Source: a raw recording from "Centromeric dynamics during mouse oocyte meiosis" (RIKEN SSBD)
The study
The collection holds confocal time-lapses of mouse oocytes in meiosis, made to follow SUMO, PIAS ligases, Sgo2 and PP2A at centromeres, and centromeric cohesion. Sgo2 (shugoshin 2) is known from other work as a protector of centromeric cohesion.

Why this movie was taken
It is one of several Sgo2-SunTag recordings with near-identical captions, and was not selected for what it shows. Left panel: Sgo2-SunTag (green) and H2B-mCherry, marking chromosomes (magenta), as a maximum projection of 10 planes 2.5 µm apart. Right panel: transmitted light, middle plane only. The field is 30 µm (0.085 µm per pixel), so part of the oocyte lies outside it. There are 141 frames about 2.1 min apart, from 0 to 293.9 min; 6 are missing and black. The stage at the first frame, the strain and any treatment are not given. Whole-field jumps are probably microscope re-centring. Images are smoothed, gamma 0.8, with fixed contrast per channel, so weak green may be mostly background; bleaching is uncorrected. Objects at different depths overlap in the projection.

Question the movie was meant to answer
Where is Sgo2-SunTag signal relative to the chromosomes, and do its location and brightness, and the chromosome arrangement, change over time?

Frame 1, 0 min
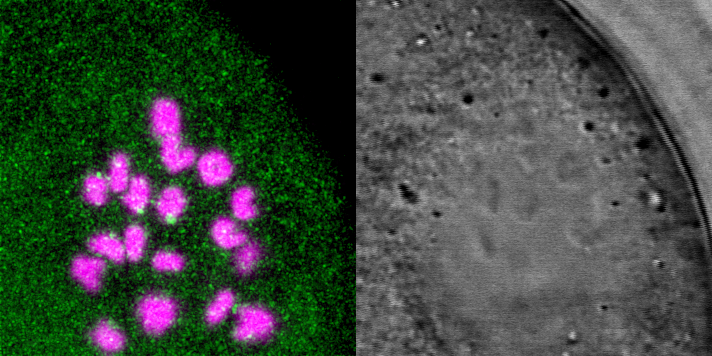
This mouse oocyte is probably in late prometaphase or metaphase of meiosis I. Condensed chromosomes lie as separate compact bodies in an organelle-poor zone below the cortex, and no nuclear envelope or nucleolus is visible in the transmitted-light plane. About 17 or 18 H2B-mCherry bodies can be separated. Mouse oocytes carry 20 bivalents in meiosis I, and some here may overlap or lie outside the field. The bodies are spread over a broad group instead of a band. In a depth projection this could be a set not yet aligned, or a metaphase plate viewed along the spindle axis, where the bivalents spread over the face of a disc. The spindle is unlabelled, so one frame cannot decide.

In a bivalent, crossovers and arm cohesion join the homologues. At anaphase I separase cleaves arm cohesin, while Sgo2 recruits PP2A, which keeps centromeric cohesin dephosphorylated and resistant to cleavage. Sister chromatids can therefore stay paired until meiosis II.

Sgo2-SunTag is concentrated in small spots at the edges or tips of only some chromosomes. Mouse centromeres lie near chromosome ends, so these spots are probably centromeric, though no centromere marker confirms it. The weak signal throughout the cytoplasm may be unbound SunTag reporter or background, so chromosomes without a clear spot cannot be called Sgo2-free. The movie can test whether these spots persist, strengthen or move as the chromosomes align and, if anaphase comes, separate.

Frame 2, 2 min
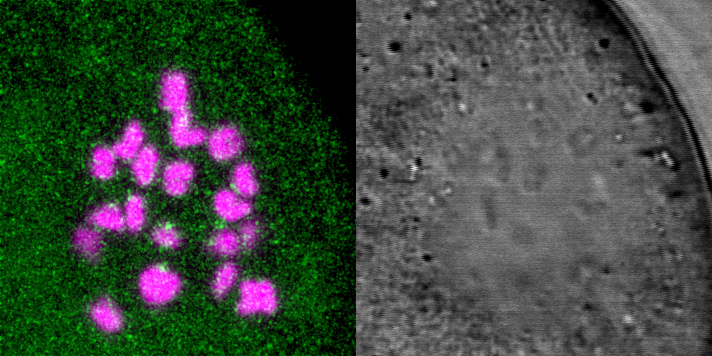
The oocyte is still in the same pre-anaphase state: its chromosomes keep their spacing and their neighbours. The cortex and chromosomes shifted together, so most of the movement is of the whole cell or the field. Neighbouring chromosomes keep almost the same arrangement, with small turns or nudges of about a micrometre at most. An extra H2B-mCherry body now appears in the cluster nearest the cortex, while one on the opposite side has dimmed, so the imaged depth has probably changed. This supports the idea that some bivalents were missed at the start.

Sgo2-SunTag spots still sit at chromosome edges, but on different chromosomes: the central one has lost its clear spot, while a small one below it and the large round one have gained theirs. Small foci can fall between planes 2.5 µm apart, so tilting or a focus shift explains this better than Sgo2 unloading and reloading within two minutes.

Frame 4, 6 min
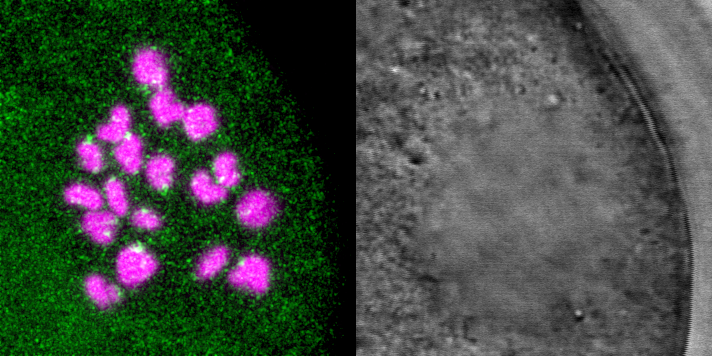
The oocyte's chromosomes keep their spread-out arrangement within the organelle-poor zone. They drift together with the cortex, and most keep their neighbours. Two fainter H2B-mCherry bodies nearest the cortex are replaced by one large, brighter body; they may overlap or have turned, and a depth shift is likely because the dim chromosome on the opposite side has also brightened. This gives no evidence of directed congression.

The central chromosome regains an Sgo2-SunTag spot at its lower tip, supporting missed sampling rather than unloading. One elongated chromosome shows its clearest spot at one tip at 4 min and at the other at 6 min, and the small chromosome below the central one also alternates sides. Two Sgo2 sites per body, one for each homologue's centromere, would explain this and fit meiosis I bivalents, although rotation could move a single site. The large round chromosome's spot is bright again, but spots flicker too much to show Sgo2 accumulating.

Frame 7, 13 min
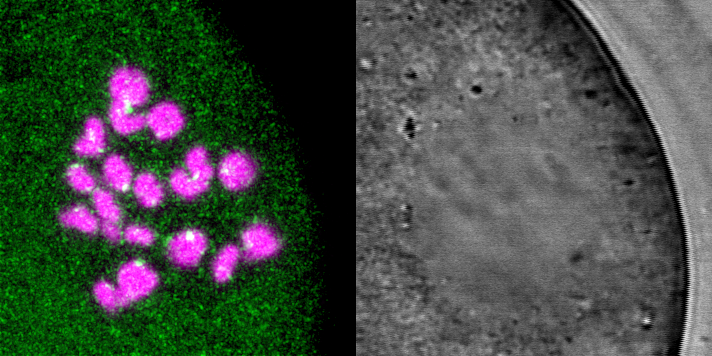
The oocyte remains before anaphase, and its chromosomes now change their arrangement measurably for the first time. Most turn in the same direction around the central group, by roughly 10-20°, and those nearest the cortex shift more, by about 3 µm relative to it. Rotation of the spindle mass or slight rolling of the oocyte probably explains the shared turn, and spindle forces may add the local shifts. A plate viewed along the spindle axis would turn as a unit in this way.

A chromosome missing from the central gap appears dimly at 8 min, then brightens and gains a strong Sgo2-SunTag spot. Gradual entry into the imaged depth explains this better than congression or Sgo2 loading, especially as the cytoplasmic texture also changes.

Sgo2-SunTag persists in the notch of the V-shaped pair and on one edge of the large chromosome opposite the cortex, so some sites are stable. One small outer chromosome shows spots near both ends at 10 min, which supports two Sgo2 sites per bivalent, although one could belong to a touching neighbour.

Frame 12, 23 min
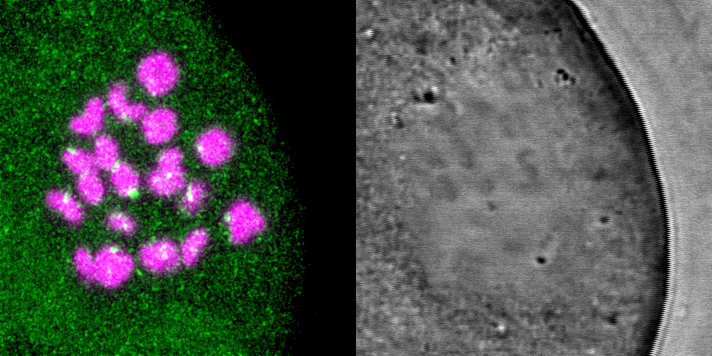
The oocyte holds its chromosomes in a steady formation, which favours a metaphase I plate viewed nearly along the spindle axis over unaligned prometaphase chromosomes. Most bodies shift by less than a micrometre between time points, neighbours stay together, and the group keeps its span of about 17 µm. Another oocyte in this collection shows an edge-on metaphase I plate of about the same length. With the spindle unlabelled, this remains an inference. At one end, a round body parts from its curved neighbour by about 1.5 µm, so these were two overlapping chromosomes; the Sgo2-SunTag spot between them goes with the round one at 15 min, then fades. The elongated chromosome opposite leaves its cortex-side neighbour by a similar distance. Microtubule forces probably contribute, though depth changes can mimic such shifts.

Sgo2-SunTag now holds one site convincingly: a spot stays at the lower tip of the central oval chromosome from 15 to 23 min despite dimming at 17 min. This suggests stable binding to a fixed, probably centromeric site. A second spot at its opposite tip at 23 min fits a bivalent, but touches a neighbour.

Beside the central V-shaped body, a faint haze at 21 min becomes a dim chromosome with a strong Sgo2-SunTag spot at 23 min, probably by entering the imaged depth.

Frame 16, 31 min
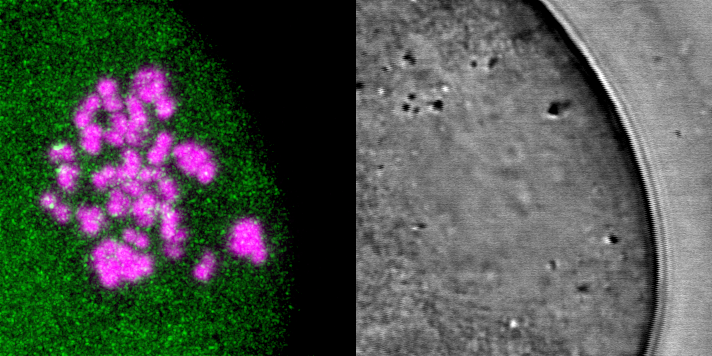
The oocyte has probably entered anaphase I, releasing the links that hold its bivalents together, as expected if separase cleaves arm cohesin and frees the homologues. At 25 min most bodies are compact and smooth; by 29 min those farthest from the cortex and the central oval show smaller lobes, and by 31 min most of the central group is in small pieces. About 19 bodies become roughly 26-30 bodies or lobes within about 4 min. This is too widespread and paired for focus change alone, though overlap and depth could contribute.

The pieces stay within the same broad outline, without two poleward groups side by side. If the plate is seen along the spindle axis, the two sets would part in depth and lie over each other in the projection, so this does not argue against spindle pulling. The near-simultaneous release after a steady arrangement suggests an ordered anaphase more than unaligned chromosomes falling apart.

Sgo2-SunTag spots persist through 29 min, then are clear mainly on small outer chromosomes. They may be starting to leave centromeres as anaphase begins, but spots have flickered before, so one frame does not settle it.

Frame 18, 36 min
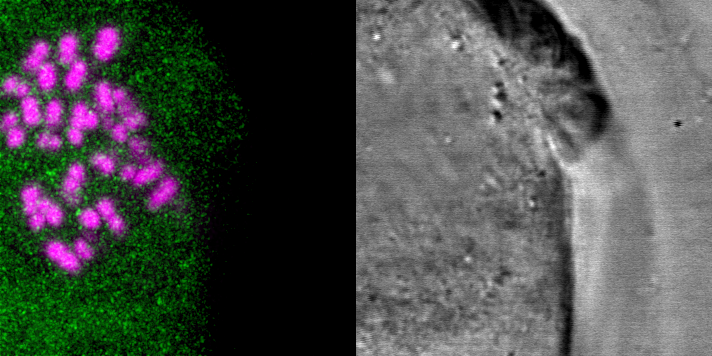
The oocyte now contracts its cortex as well as separating its chromosomes, which supports anaphase. In mouse oocytes, APC/C activation frees separase and lowers CDK1 activity; the fall in CDK1 also drives actin-dependent movement of the spindle into the cortex, which bulges before the furrow cuts off a polar body (PMC6168559). The cortex starts to part from the zona pellucida at 34 min. By 36 min it has flattened and pulled in by about 7 µm while a particle outside stays nearly still, so the cell itself moved. A rounded lobe bulges beside the flattened stretch. It may be a polar body beginning to form, but no chromosomes are clearly inside it.

Large bodies that remained compact at 31 min, notably the one farthest from the cortex, resolve into smaller rods and paired lobes by 34 min. Many rods at 36 min are two-lobed, as dyads of two joined sister chromatids would be. Two poleward sets are not yet clear side by side, but sets parting in depth would overlap in the projection.

Sgo2-SunTag spots remain on a few chromosomes at 34 min, but none stands out at 36 min, when the rods are well resolved. This favours Sgo2 leaving centromeres over spots being hidden by crowding, although the contraction also changes the sampled depth.

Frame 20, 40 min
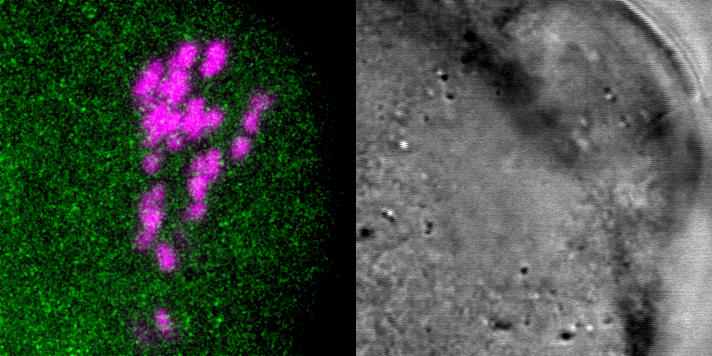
The oocyte is pulling its chromosome sets apart, and the anaphase array now turns into view. About half of the H2B-mCherry signal leaves the imaged region between 34 and 42 min, as expected if one of two overlapping sets moves out of depth or past the edge of the field. The chromosomes that remain form a long, narrow array, about 15 by 20 µm at 36 min and 12 by 26 µm at 40 min. Most draw together in a dense cluster near the bulging lobe, while others trail from it as strings of rods. The rods, which pointed in many directions at 31 min, lie mostly parallel to the array's long axis by 40 min, as chromosome arms do on an anaphase spindle. A faint body appears at the far end, in the direction the other set would take. Cell rolling or spindle tilt, together with poleward pulling and spindle elongation, probably explains the new outline.

The lobe widens, and a dark band deepens between it and the cell body, as a furrow or fold would. By 40 min several chromosomes project over the lobe, which none clearly did at 36 min. They may be entering a forming polar body, but the projection cannot show whether they lie at its depth.

Sgo2-SunTag reappears as a few small spots at chromosome edges at 38 min, so the blank look at 36 min was not complete loss. At 40 min none stands out although many rods are separate, which strengthens the case for a decline.

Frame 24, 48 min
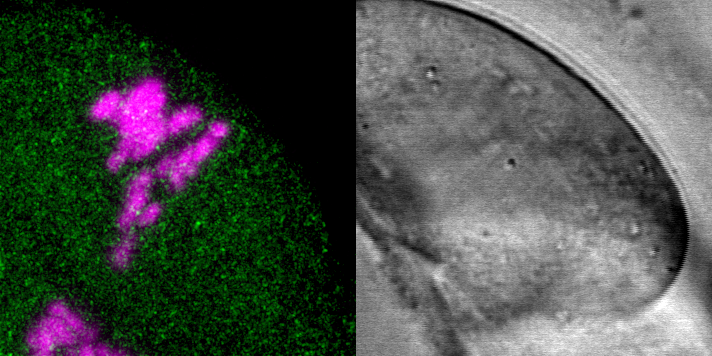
The oocyte is now pinching off a large lobe and dividing its chromosomes between the lobe and the cell body, so this looks like anaphase with polar-body extrusion. From 42 min the lobe gains a sharp outer membrane, and by 48 min it has swollen from about 16 to 21 µm across, while the boundary with the cell body becomes a distinct fold. Actomyosin constriction probably drives this, though a change in focal plane or rolling may exaggerate the growth.

The larger chromosome group compacts over the lobe. One rod at its trailing end breaks away after 44 min toward a second mass, and by 48 min a gap of about 4 µm parts the groups, with the second mass on the cell-body side of the fold. The rods still string out between the groups along one axis, with laggards last to leave the middle, as on an elongating anaphase spindle.

Only isolated Sgo2-SunTag specks remain near chromosomes. The trailing rods, which are well separated, carry no lasting spots, so crowding alone cannot explain the loss and centromeric Sgo2 has probably fallen below detection.

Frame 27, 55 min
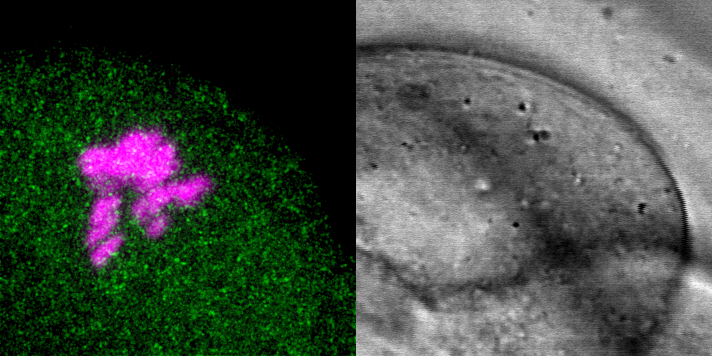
The oocyte is completing the division: the chromosomes in the lobe are gathering into one compact set, as in late anaphase or early telophase. This set shortens from about 16 to 12 µm. The main cluster broadens into a dense band, while several rods still hang from it as two short strings instead of lying apart. Poleward spindle pull probably draws in these laggards, although tilting would also shorten the set. The second mass leaves view as the whole scene shifts by about 4 µm, so its disappearance is not a chromosome event.

A notch appears where the lobe meets the neighbouring cytoplasm at 50 min and persists at 55 min, supporting constriction by an actomyosin ring. The lobe now spans at least 25 µm, large for a polar body. My earlier naming of lobe and cell body is therefore uncertain: division may be unusually equal, or the lobe may be the oocyte itself.

Sgo2-SunTag forms no persistent chromosomal spots, only specks like those in the cytoplasm, which strengthens the case for its decline at centromeres.

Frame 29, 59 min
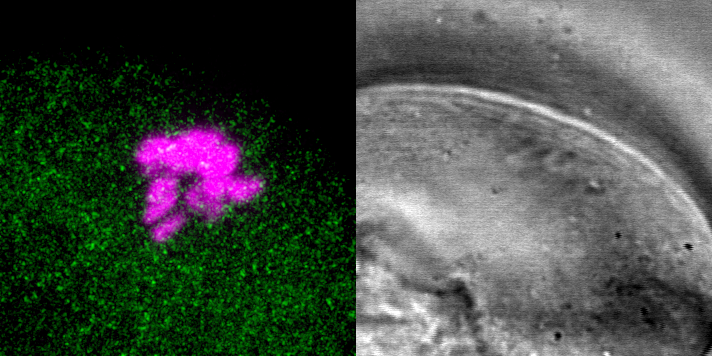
The oocyte keeps drawing its separated chromosomes into one compact set, continuing the late-anaphase or telophase-like gathering. The set shortens from about 12 to 10 µm, mostly by 57 min, as the trailing strings close on the dense band and those on one side merge into a single mass. Poleward microtubule pull and chromosome clumping probably contribute, although tilting would also shorten it. Separate rods remain visible in the other string, so the chromosomes show no sign of decondensing. The later sideways move carries chromosomes and cytoplasm together, so it is not segregation.

The transmitted plane has shifted depth, as the cortex flips contrast, so the set's apparent approach to it is uncertain. The inner fold persists, but the outer notch looks shallower at 57 min and is then mostly outside the field, so ring constriction is neither strengthened nor excluded.

Sgo2-SunTag still forms no lasting chromosomal spots. A few pale specks overlie the dense band, but similar ones occur in the cytoplasm, consistent with low centromeric Sgo2.

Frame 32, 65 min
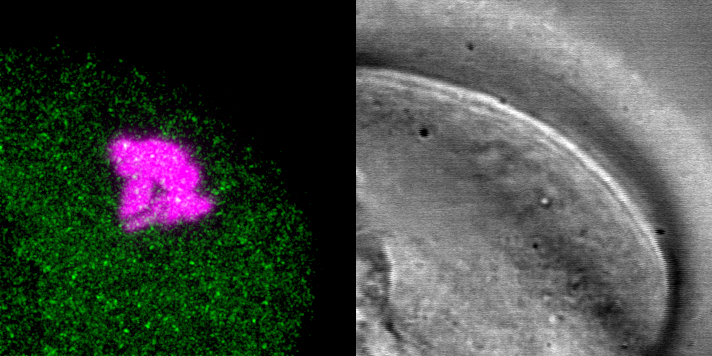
The oocyte keeps packing this chromosome set together, now in a telophase-like way, without yet spreading it onto a new spindle. The set keeps its length of about 10 µm, but its projected area falls from about 61 to 52 µm² as the last two strings close against the dense band. By 65 min their inner ends meet, leaving a ring-like mass around a shrinking gap, and H2B-mCherry grows brighter as the chromatin packs. Converging microtubules and clumping chromosome surfaces probably cause this, and the gap may mark the spindle axis seen obliquely, though tilt would also alter the outline. One rod is still distinct, so lost boundaries mean crowding rather than decondensation. From other work, mouse oocytes enter meiosis II without an interphase.

The cortex beside the set stays smoothly curved and the inner fold persists, without measurable further constriction.

Sgo2-SunTag shows a few pale specks over the mass, slightly more at 65 min, but none holds its place convincingly. This does not show reloading at centromeres.

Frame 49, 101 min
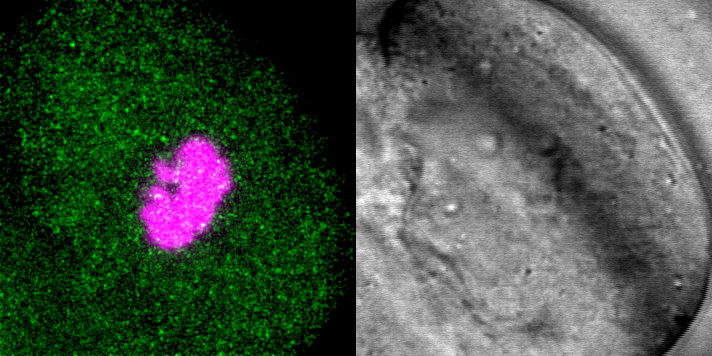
The oocyte seems to move from telophase-like packing toward the first loosening of this chromosome set, as might precede meiosis II spindle assembly. The ring's gap closes by 71 min, and the chromosomes stay in one block of about 6 by 9 µm until 88 min. Small lobes then appear on the side away from the cortex, and by 101 min they flank a cleft, giving a C-shaped mass. Chromosomes may be spreading around new microtubules, but turning could also expose an existing hollow. The long axis does turn gradually, by roughly 30-40°. H2B-mCherry is too bright to exclude some decondensation.

The set also lies deeper, its centre going from about 5-6 to 11 µm from the visible cortex. Because the transmitted plane changes too, rolling may explain this better than inward transport. The fold persists without clear abscission.

Sgo2-SunTag shows pale specks beside the cleft at 94 and 101 min. They hint at returning sites, but similar cytoplasmic specks and the thinner chromatin there leave reloading unproven.

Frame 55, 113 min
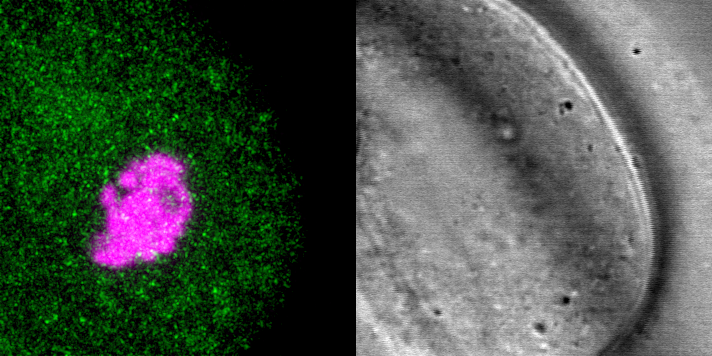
The chromosome set is turning and remodelling, but it is not clearly dispersing onto a meiosis II spindle. Its C-shape holds until about 107 min. It then narrows as the cleft shallows, becomes a slender, slanted block at 111 min, and by 113 min is broad again and about 11 µm long, up from 9-10 µm. An uneven or partly hollow mass turning out of the plane best explains this narrowing and widening within 6 min, with new microtubules probably supplying some of the force. The 113 min outline, with lobes on the inner side, a dimmer pocket toward the cortex and one drawn-out end, could mean real loosening. Because the 101 min cleft did not simply keep widening, my case for steady opening is weaker.

The set stays about 11 µm from the visible cortex, so its inward trend has stopped. The fold has moved out of view, which says nothing about abscission.

Sgo2-SunTag specks overlie the mass, including the pocket at 113 min, but none keeps one site, so centromeric reloading remains unproven.

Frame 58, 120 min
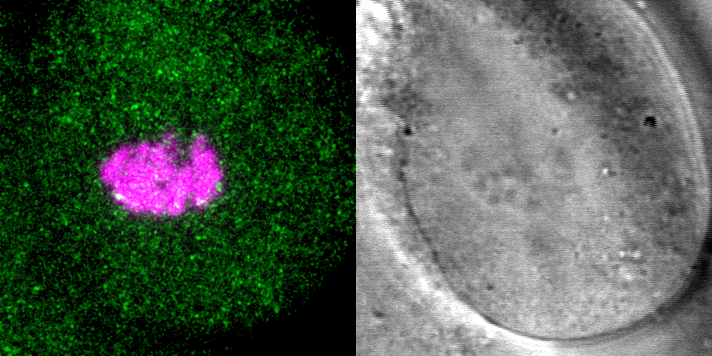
This chromosome set is opening into distinguishable rods, the best evidence yet that it is loosening as if onto a meiosis II spindle. By 115 min rounded lobes line its inner side, and by 118 min finger-like arms project there with real gaps between them. At 120 min one rod stays split off by a deep cleft, although the rest look denser again. The long axis turns by about 50° by 118 min while its length stays near 10-12 µm, so turning exposes some of these gaps. Microtubule forces probably also part the chromosomes, and the sharp arms argue against decondensation.

Sgo2-SunTag begins to return to this set. Since about 40 min the spots on it had been no brighter than cytoplasmic specks; at 115 and 120 min they exceed them, though not clearly at 118 min. They mark the edge opposite the free arms, as centromeres clustered on one side with arms trailing would. At 120 min the set covers no more area than at 103-107 min, when no such spots stood out, so unpacking alone is a weak explanation and recruitment at centromeres is more likely.

The lobe's inner boundary returns to view as a continuous smooth edge, giving a compartment about 26 µm wide. Division therefore appears well advanced, but abscission remains unseen.

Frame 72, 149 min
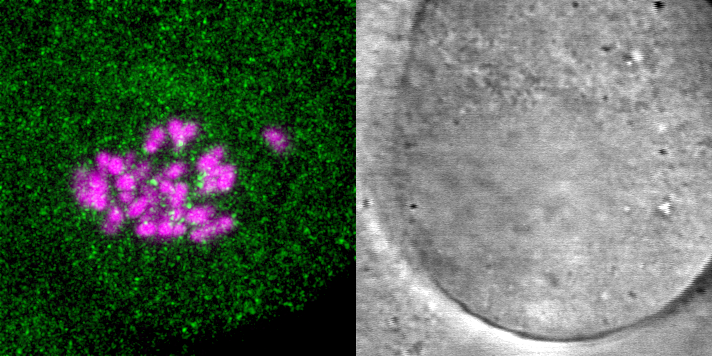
This chromosome set regains Sgo2-SunTag and then disperses, as expected when the egg enters meiosis II without an interphase. Spots are clear from 122 to 132 min, at about the brightness of those before anaphase, while the mass is still packed. Crowding equally tight at 100-109 min showed none, so this is better explained by Sgo2 being recruited again than by hidden sites being exposed. In other work, Sgo2 leaves mouse centromeres in late anaphase I and accumulates there again in meiosis II (PMC12436617). The spots lie at rod ends around the inner gaps at 139 min and cluster on inward faces at 149 min. Inward centromeres with outward arms, as around a forming spindle, would explain this.

The mass stays about 10.5 µm long until 124 min, then opens to about 12.5 µm at 134 min and 14 by 10 µm at 149 min, breaking into short rods and lobes, probably pulled apart by new spindle microtubules. Roughly 20 can be picked out, which would fit 20 dyads, though overlap makes the count loose. Size and separation grow together, so turning alone no longer explains the loosening. The compact rods argue against decondensation. One chromosome lies about 3 µm clear of the rest at 149 min; it may have been pulled away or entered the imaged depth.

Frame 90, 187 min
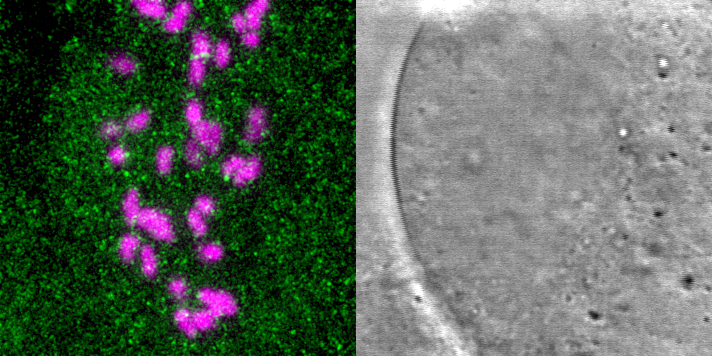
This chromosome set is being pulled out into a long, loose array, but it does not form a meiosis II plate. It spreads from about 14 µm at 149 min to 25-27 µm by 168 min, then changes little in span before running out of the field. Many rods line up with the array's long axis, suggesting microtubule forces along it, probably without stable biorientation. The organelle-rich cytoplasm turns with the array, so rolling of the cell explains the reorientation and, by exposing a former depth axis, perhaps some of the lengthening.

About 30 bodies now separate. Once arm cohesion is gone, a dyad's two chromatids are held mainly near the centromere and can splay into two lobes or end-to-end rods, so 20 dyads could give up to 40 bodies. The count therefore fits 20 dyads, although some separated sisters or chromosomes from the other set cannot be excluded.

Sgo2-SunTag is brightest from 155 to 168 min, often where rods meet, as expected at joined centromeres. Fewer spots stand out afterwards, though one lies between two end-to-end bodies at 185 min. This may be centromeric decline. Cytoplasmic Sgo2-SunTag stays almost level, so bleaching explains little of it, but depth could contribute.

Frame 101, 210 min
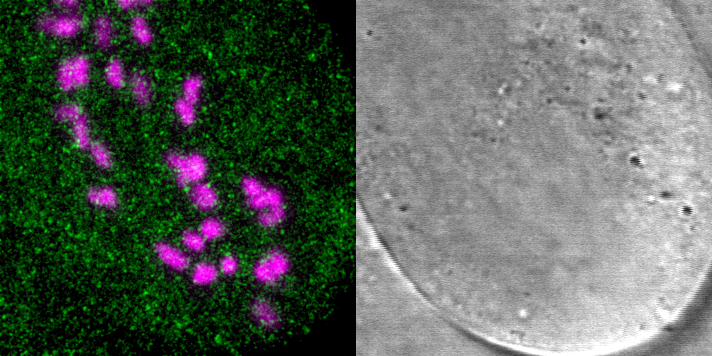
The oocyte still does not form a metaphase II plate; its chromosomes remain condensed and strung along a loose array. The bodies rearrange within it: they form short, zigzag strings at 195-202 min, then more separate rods and round bodies by 206-210 min. The cortex-facing end fans from about 5 to 11 µm across while the array slants. Unbalanced microtubule forces probably move chromosomes without stable biorientation, but the organelle-rich cytoplasm turns too, so rolling could cause much of the slant and fan. Two-lobed bodies persist, so I see no synchronous sister separation.

The compartment's rounded end comes fully into view at 210 min, at least 29 µm across, which makes an ordinary small polar body less likely. The outermost chromosome overlies cytoplasm about 3 µm from this cortex.

Sgo2-SunTag marks a few contacts or rod ends from 191 to 206 min, notably a junction at 195 min and a tip at 202 min. None stands out at 210 min. This is compatible with continued decline at centromeres, though earlier spots also flickered, and bleaching and depth could contribute.

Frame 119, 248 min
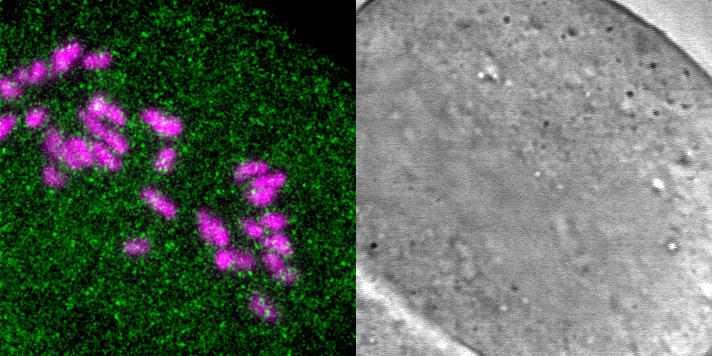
The oocyte keeps its chromosomes condensed and strewn along the array, with no metaphase II plate and no second anaphase. From 216 min they sort into two loose groups, parted by up to about 5 µm at 229-235 min. The group centres stay about 17-18 µm apart, and by 241-248 min rods occupy the gap again. This is therefore not poleward segregation; spindle forces probably shuffle chromosomes without stable biorientation. Both groups form open arcs or short rows, and by 248 min several rods lie parallel along the array. The bodies show no synchronous splitting.

The array turns by about 20-25° along with the cortex, so rotation of the whole cell explains the new slant better than spindle movement within it.

Sgo2-SunTag appears only as pale specks on chromosomes, a little more often from 229 min. They resemble cytoplasmic specks and none holds a site, while H2B-mCherry dims on several bodies, which could make them easier to see. Centromeric Sgo2 thus remains low or undetected, with no clear reloading.

